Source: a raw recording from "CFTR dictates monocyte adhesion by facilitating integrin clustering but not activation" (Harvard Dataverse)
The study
The authors ask how CFTR, the protein mutated in cystic fibrosis, affects the adhesion of monocytes and their integrins. In this assay, monocytes are filmed under flow with or without the chemokine CCL2 and with 0, 10 or 50 µM CFTR inhibitor. The paper describes a chamber coated with P-selectin and ICAM-1.

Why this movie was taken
It is one of many fields recorded on three days to compare these conditions. Here the cells had 10 µM CFTR inhibitor (compound and timing not recorded) and, judging from the folder label, no CCL2. The image is transmitted light with DIC-like relief; nothing is fluorescent and integrins are not labelled, so their state cannot be seen. Flow runs right to left (inferred from motion). Dark bands at top and bottom appear to be the channel walls. There are 30 raw frames, 0.1 s apart (inferred), from 0 to 2.9 s; the field is 512 x 512 px at about 0.97 µm per pixel (inferred). Contrast is fixed, with no registration or shading correction. Shear stress, cell source and time since flow began are unknown. 'Adherence' names the assay, not what each cell does.

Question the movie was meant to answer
How do monocytes given this inhibitor dose without CCL2 behave on the coated surface under flow over about 3 s?

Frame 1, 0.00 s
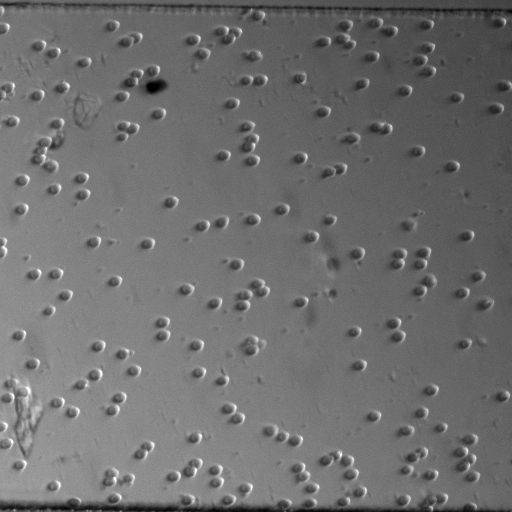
Monocytes leave the blood by first tethering and rolling, then stopping, and this chamber rebuilds those steps on a coated floor. In general, PSGL-1 on the monocyte forms brief, load-bearing bonds with P-selectin, which break at the rear as new ones form at the front, so the cell rolls. ICAM-1 is the ligand for the β2 integrins LFA-1 and Mac-1, which hold firmly only once activated. CCL2, acting through CCR2, normally supplies that inside-out signal within seconds or less; here it is apparently absent. CFTR is an anion channel. Other work disagrees on what its loss does: agonist-driven integrin activation is reported as defective in cystic fibrosis monocytes (PMC8699441), while a later report finds activation intact but integrin clustering poor (PMC13685610). This field therefore probes what selectin bonds and baseline integrin activity can do with CFTR partly or fully inhibited.

Well over a hundred monocytes already lie on or near the floor, most sharing one focal plane, so the population has accumulated before filming began. Nearly all are compact and round, with no obvious flattening or lamellipodia, as expected of cells that are rolling or recently arrested. Near the lower wall, what is probably an unbound cell smears over 40 µm or more in this one exposure, so not everything that passes binds. Several monocytes sit in pairs or short chains, perhaps because a bound cell slows or captures those arriving behind it, though chance contact could also do this. One frame cannot separate rolling from arrested or merely settled cells.

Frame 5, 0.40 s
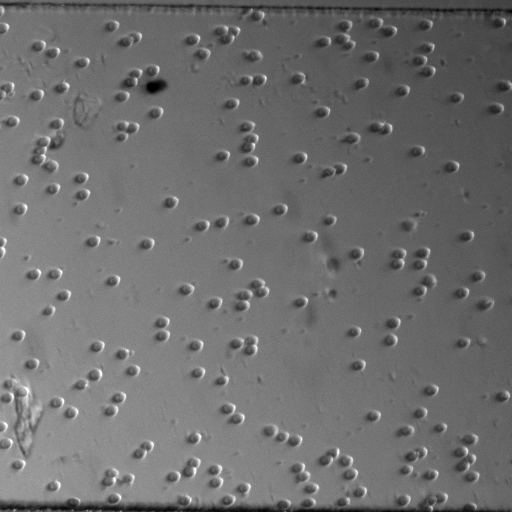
Selectin-type rolling now looks like the main behaviour: most monocytes creep downstream, typically by about 0.6 µm in 0.4 s (near 1.5 µm/s), and roughly a fifth of these exceed 1 µm, while others show no measurable shift. Because neighbours under the same flow differ, bonds to the floor are probably setting the pace, though P-selectin and integrin contributions cannot be separated here.

One monocyte passes a bound pair. It is smeared from just upstream of them at first, then sharp just downstream of them 0.1 s later, having covered about 18 µm (near 190 µm/s), and then moves only about 1 µm from 0.2 to 0.4 s. Fast-forming selectin tethers would brake it like this. The movie opens mid-passage, so it may be newly captured or an already tethered cell that slipped. Elsewhere, one member of a pair slips about 7 µm downstream and 4 µm sideways between 0.1 and 0.3 s; its smear joins the old and new positions, so one cell losing and regaining bonds explains it.

A small body, probably a platelet or cell fragment, flows in near 450 µm/s and by 0.4 s stops against the rear of one monocyte, showing how fast unbound material passes. Tethering therefore persists at this inhibitor dose, but 0.4 s is too short to call still cells firmly arrested.

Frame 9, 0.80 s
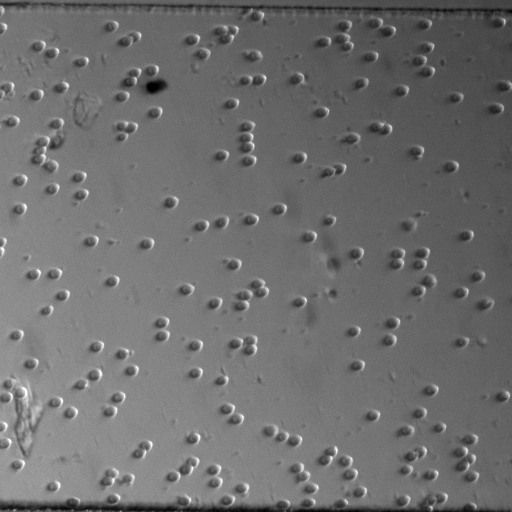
The monocytes keep rolling slowly, and their floor bonds hold under load: I see no clear detachment or new monocyte capture in this interval. The creeping cells again advance only about 0.6 µm in 0.4 s, while others remain in place. The mixture of creeping and stationary cells has therefore lasted through two intervals, which fits local differences in bond number or lifetime better than a brief change in flow.

A few cells take larger steps. The second monocyte in a four-cell column slips about 4 µm between 0.6 and 0.8 s, most of it in 0.1 s (near 30 µm/s), and comes into line with its neighbours; members of small groups near the lower channel wall shift about 3-4 µm. Probably their rear tethers broke and new ones caught them, though pivoting around a touching neighbour is also possible.

The small body that reached one monocyte is now clearly attached: it sits on that cell's rear flank at 0.5 s and moves toward its side by 0.8 s. Monocytes commonly bind platelets through P-selectin and PSGL-1, but its identity is a guess.

The cells stay round without visible spreading, so nothing here indicates post-arrest remodelling. The stationary cells could be integrin-held or simply between selectin-bond failures.

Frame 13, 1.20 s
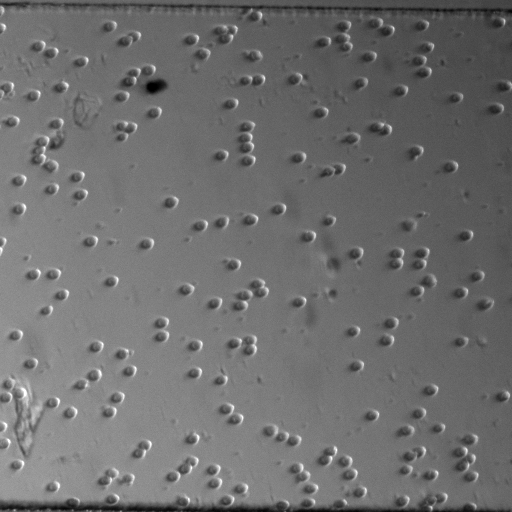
The monocytes keep rolling in short, uneven steps, and their floor bonds still hold: again I see no clear capture or detachment. The creeping cells typically advance about 0.6 µm in 0.4 s, and a handful go about 3 µm (roughly 7 µm/s), including a cell near the upper channel wall. Some of these larger steps are made by monocytes with no touching neighbour, so pivoting around another cell cannot explain all of them; a tether breaking and the next one catching is more likely.

Two cells show the catching half of that cycle. The second monocyte in the four-cell column, which slipped earlier, now moves only about 1 µm, and a cell just upstream of the lower debris advances about 3 µm, mostly by 1.0 s, then nearly stops. A pause is therefore not by itself evidence of integrin arrest. Other monocytes have hardly moved, and they remain round; longer-lived selectin bonds or some baseline integrin binding could hold them.

The small attached body swings from the rear half of its monocyte past the cell's middle, travelling about 6 µm while the cell advances less than 1 µm. Flow is probably dragging it round on a flexible attachment, so it does not measure the cell's own rotation.

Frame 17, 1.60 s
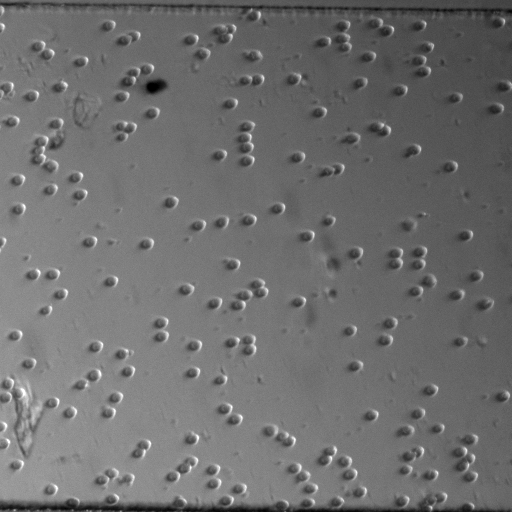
The monocytes' slow rolling now resolves into single stick-release steps. One isolated cell in the upstream half of the lower field barely moves until 1.3 s, advances about 3 µm by 1.5 s, most of it in the last 0.1 s, then slows. The most upstream member of a three-cell chain does most of its roughly 5 µm advance in the first 0.1 s, meets its neighbour and almost stops. Another cell holds until about 1.4 s, then slips about 3 µm by 1.6 s, partly sideways.

Because these steps come at different times while neighbours hold and the typical pace stays even, they fit local bond failure, probably P-selectin-PSGL-1 tethers giving way at the rear and others taking the load, better than a flow pulse. In the chain, contact may also help brake the cell.

Most other monocytes creep about 1 µm or less, and the previously slipping column cell moves under 1 µm. The monocyte carrying the small body advances about 2 µm as that body reaches its downstream end. I see no clear capture, detachment or spreading. Since a cell can pause and then jump, 0.4 s of stillness cannot establish integrin arrest.

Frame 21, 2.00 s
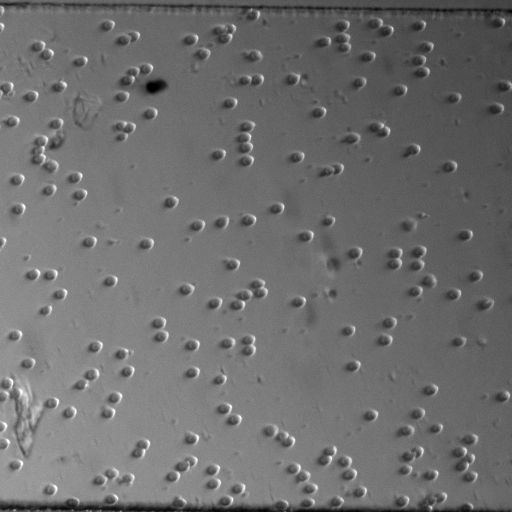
The monocytes keep rolling on bonds that fail and re-form cell by cell, and none clearly detaches or arrives. The clearest case is the monocyte that passed a touching pair at the start and now lies just downstream of it. It moves about 1-1.5 µm by 1.7 s, slows until 1.9 s, then slips about 2 µm in 0.1 s, for a total of about 4-5 µm, opening a gap from the pair, which hardly moves. Its rear is drawn to a point facing the pair from 1.6 to 1.9 s and is rounded again after the slip. A stretched rear attachment, to the floor or to the pair, probably gave way, so any cell contact did not hold this monocyte for long.

A nearby stacked pair shows the same independence: one member creeps about 2 µm downstream while the other stays put under nearly the same flow. Differences in selectin bond number or lifetime could explain this, as could some baseline integrin binding in the still cell. Most others advance 2 µm or less, staying round. With CFTR inhibited and CCL2 apparently absent, slow rolling persists, but without a control its speed cannot be credited to the inhibitor.

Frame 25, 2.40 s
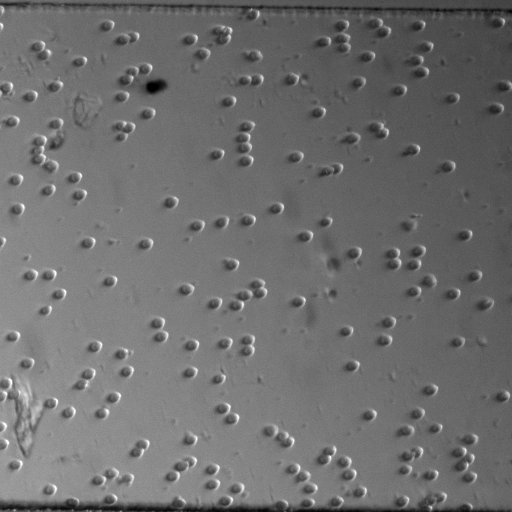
Rolling now shows its release phase most clearly, and partly in step across the field. The creeping monocytes almost pause at 2.1 s, then typically advance at nearly twice their usual pace at 2.3 s, so a small fluctuation in flow, or uneven frame timing, probably adds to bond failure here.

One monocyte in the lower downstream part of the field creeps about 1 µm until 2.2 s, then slips about 2.5 µm in each of two successive 0.1 s steps, roughly 25 µm/s, while its nearest neighbour advances only about 1 µm. Its rear tethers, probably P-selectin-PSGL-1, seem to have failed faster than new ones took the load, and a brief rise in drag could have triggered that. It is still moving when last seen, so re-arrest is not yet shown.

Another monocyte just downstream rolls more evenly, creeping about 3-4 µm past a touching partner that stays put, which suggests bond turnover without a single large break. The cell that left its pair earlier adds only about 2-3 µm. Most others move 2 µm or less, and none clearly detaches, arrives or spreads. Floor adhesion therefore limits even the larger slips; the still cells could be held by longer-lived selectin bonds or baseline integrin binding.

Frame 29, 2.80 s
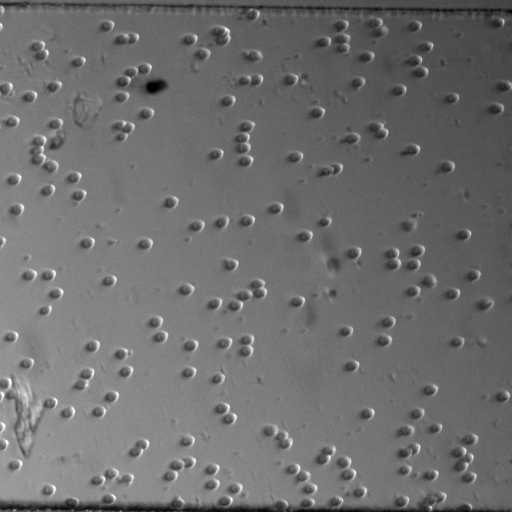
The monocytes' bonds are still turning over, some by steady creep and some by sudden release. Beside the upper channel wall, one member of a pair creeps about 2 µm by 2.7 s and is then smeared along the flow at 2.8 s, while its partner stays sharp and nearly still. The smear begins at the cell's last position and runs downstream, so this is the cell slipping during the exposure; its rear tethers have probably just failed. Whether it is caught again is not yet shown, and I would not count a detachment.

Elsewhere the catch follows the slip. The lower downstream monocyte last seen slipping moves about 1.5 µm by 2.5 s and 1 µm more by 2.6 s, then almost stops, as expected if new P-selectin tethers take the load. Near the lower wall, two touching cells shift about 4 µm together between 2.5 and 2.7 s, moving obliquely across the flow at the same pace, so contact may sometimes couple rolling cells, unlike the pairs that separated. Most others move 2 µm or less and stay round.

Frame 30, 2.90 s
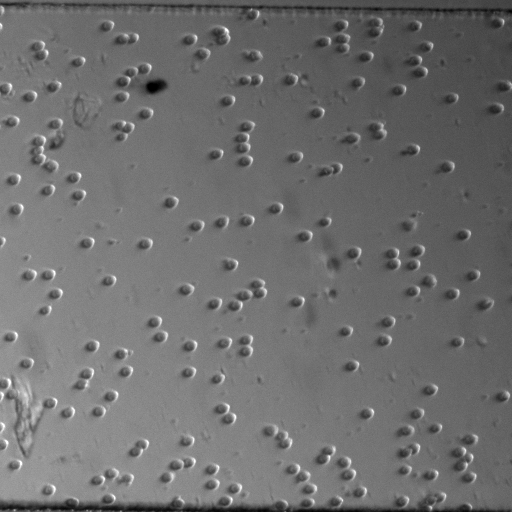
The bonds that failed beside the upper channel wall have caught the cell again, at least for the moment. The monocyte smeared at 2.8 s is sharp once more, about 4 µm further downstream and tucked beside its still partner. The smear joined its old and new positions, so one cell slipping and being braked fits, probably by new P-selectin bonds and perhaps helped by contact with the partner. The movie ends before we learn whether it holds.

Near the lower wall, one monocyte slips about 4 µm in 0.1 s, drawing away from a touching neighbour that barely moves, again pointing to cell-by-cell bond failure. This cell had advanced only about 1 µm in the first 2.4 s, so even a stillness of seconds did not mean firm arrest. Most others creep about 0.5 µm or less and stay round.

Over 2.9 s, then, about four-fifths of these monocytes roll slowly and intermittently, the rest hold still, and I see no clear loss. Tethering persists at this inhibitor dose without CCL2, but firm arrest and any effect of CFTR need longer recordings and controls.

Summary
In general, monocytes roll because P-selectin-PSGL-1 bonds break at the rear as new ones form at the front. Firm arrest needs activated β2 integrins on ICAM-1, normally driven by chemokines such as CCL2. Here, monocytes given CFTR inhibitor without CCL2 mostly creep downstream. From 0 to 2.9 s, rolling cells typically advance about 5-6 µm, near 2 µm/s, and faster ones about 8-14 µm. About a fifth move less than 0.5 µm. One monocyte, newly captured or slipping, passes a bound pair in the first 0.1 s, then rolls about 11 µm between 0.8 and 2.9 s, so braking led to rolling, not arrest. Single cells pause, slip 2-5 µm and usually catch again, clearest at 1.4-1.6 and 2.2-2.6 s. Neighbours mostly slip at different times, which fits local bond failure, but rolling cells briefly slow at 2.1 s and speed up at 2.3 s together, so flow or frame timing may add a little. Cells that blur at 0.2 and 2.8 s are slipping during the exposure and are sharp again 0.1 s later. A small body, probably a platelet or cell fragment, is caught by one monocyte at 0.4-0.5 s and swings to its downstream end by 1.6 s. I see no certain detachment and no obvious spreading.

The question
The movie answers partly. At 10 µM inhibitor without CCL2, monocytes stay tethered and mostly roll slowly and unevenly, while a minority remain in place. Comparing 0.00 with 2.90 s shows both behaviours, and the frames at 0.80, 1.60 and 2.40 s show that creeping persists throughout. The still cells are candidates for arrest, but one monocyte moved only 1 µm in 2.4 s and then slipped 4 µm, so stillness over 3 s is weak proof. The movie cannot say whether integrins, selectins or both hold any cell. Nor can it show whether the inhibitor changed speed, capture or arrest. Over the same 2.9 s, two other fields at this dose held about 2% and 24% of cells still and two untreated fields 11% and 16%, so field-to-field spread hides any effect. One CCL2 field without inhibitor held 43% still, the expected direction. More matched fields, at known shear and recorded for longer, are needed.

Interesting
1. Some monocytes swing around a still partner. In the upper upstream field, one moves from behind its neighbour to beside it by 2.40-2.90 s, staying in contact. Cell-cell adhesion or flow around an obstacle could steer it. The movement is clear, the cause uncertain. Blocking PSGL-1 or L-selectin, or using inert beads, would separate these.

2. Still and rolling monocytes coexist, and about a fifth of the tracked cells do not shift measurably between 0.00 and 2.90 s. They could have more selectin bonds, pre-active integrins or a patchier coating beneath them. I am moderately confident they form a distinct group. Longer tracking with β2-blocking antibody, integrin-activation reporters and coating maps would test this.

3. Typical speed, about 2 µm/s, is low. In neutrophils, P-selectin engagement can activate β2 integrins locally within a second without chemokine (PMC9692129), and β2 integrins slow rolling; monocytes here might do likewise despite the inhibitor. This is speculative because shear is unknown. Comparing floors with and without ICAM-1, with LFA-1 blockade, would test it.

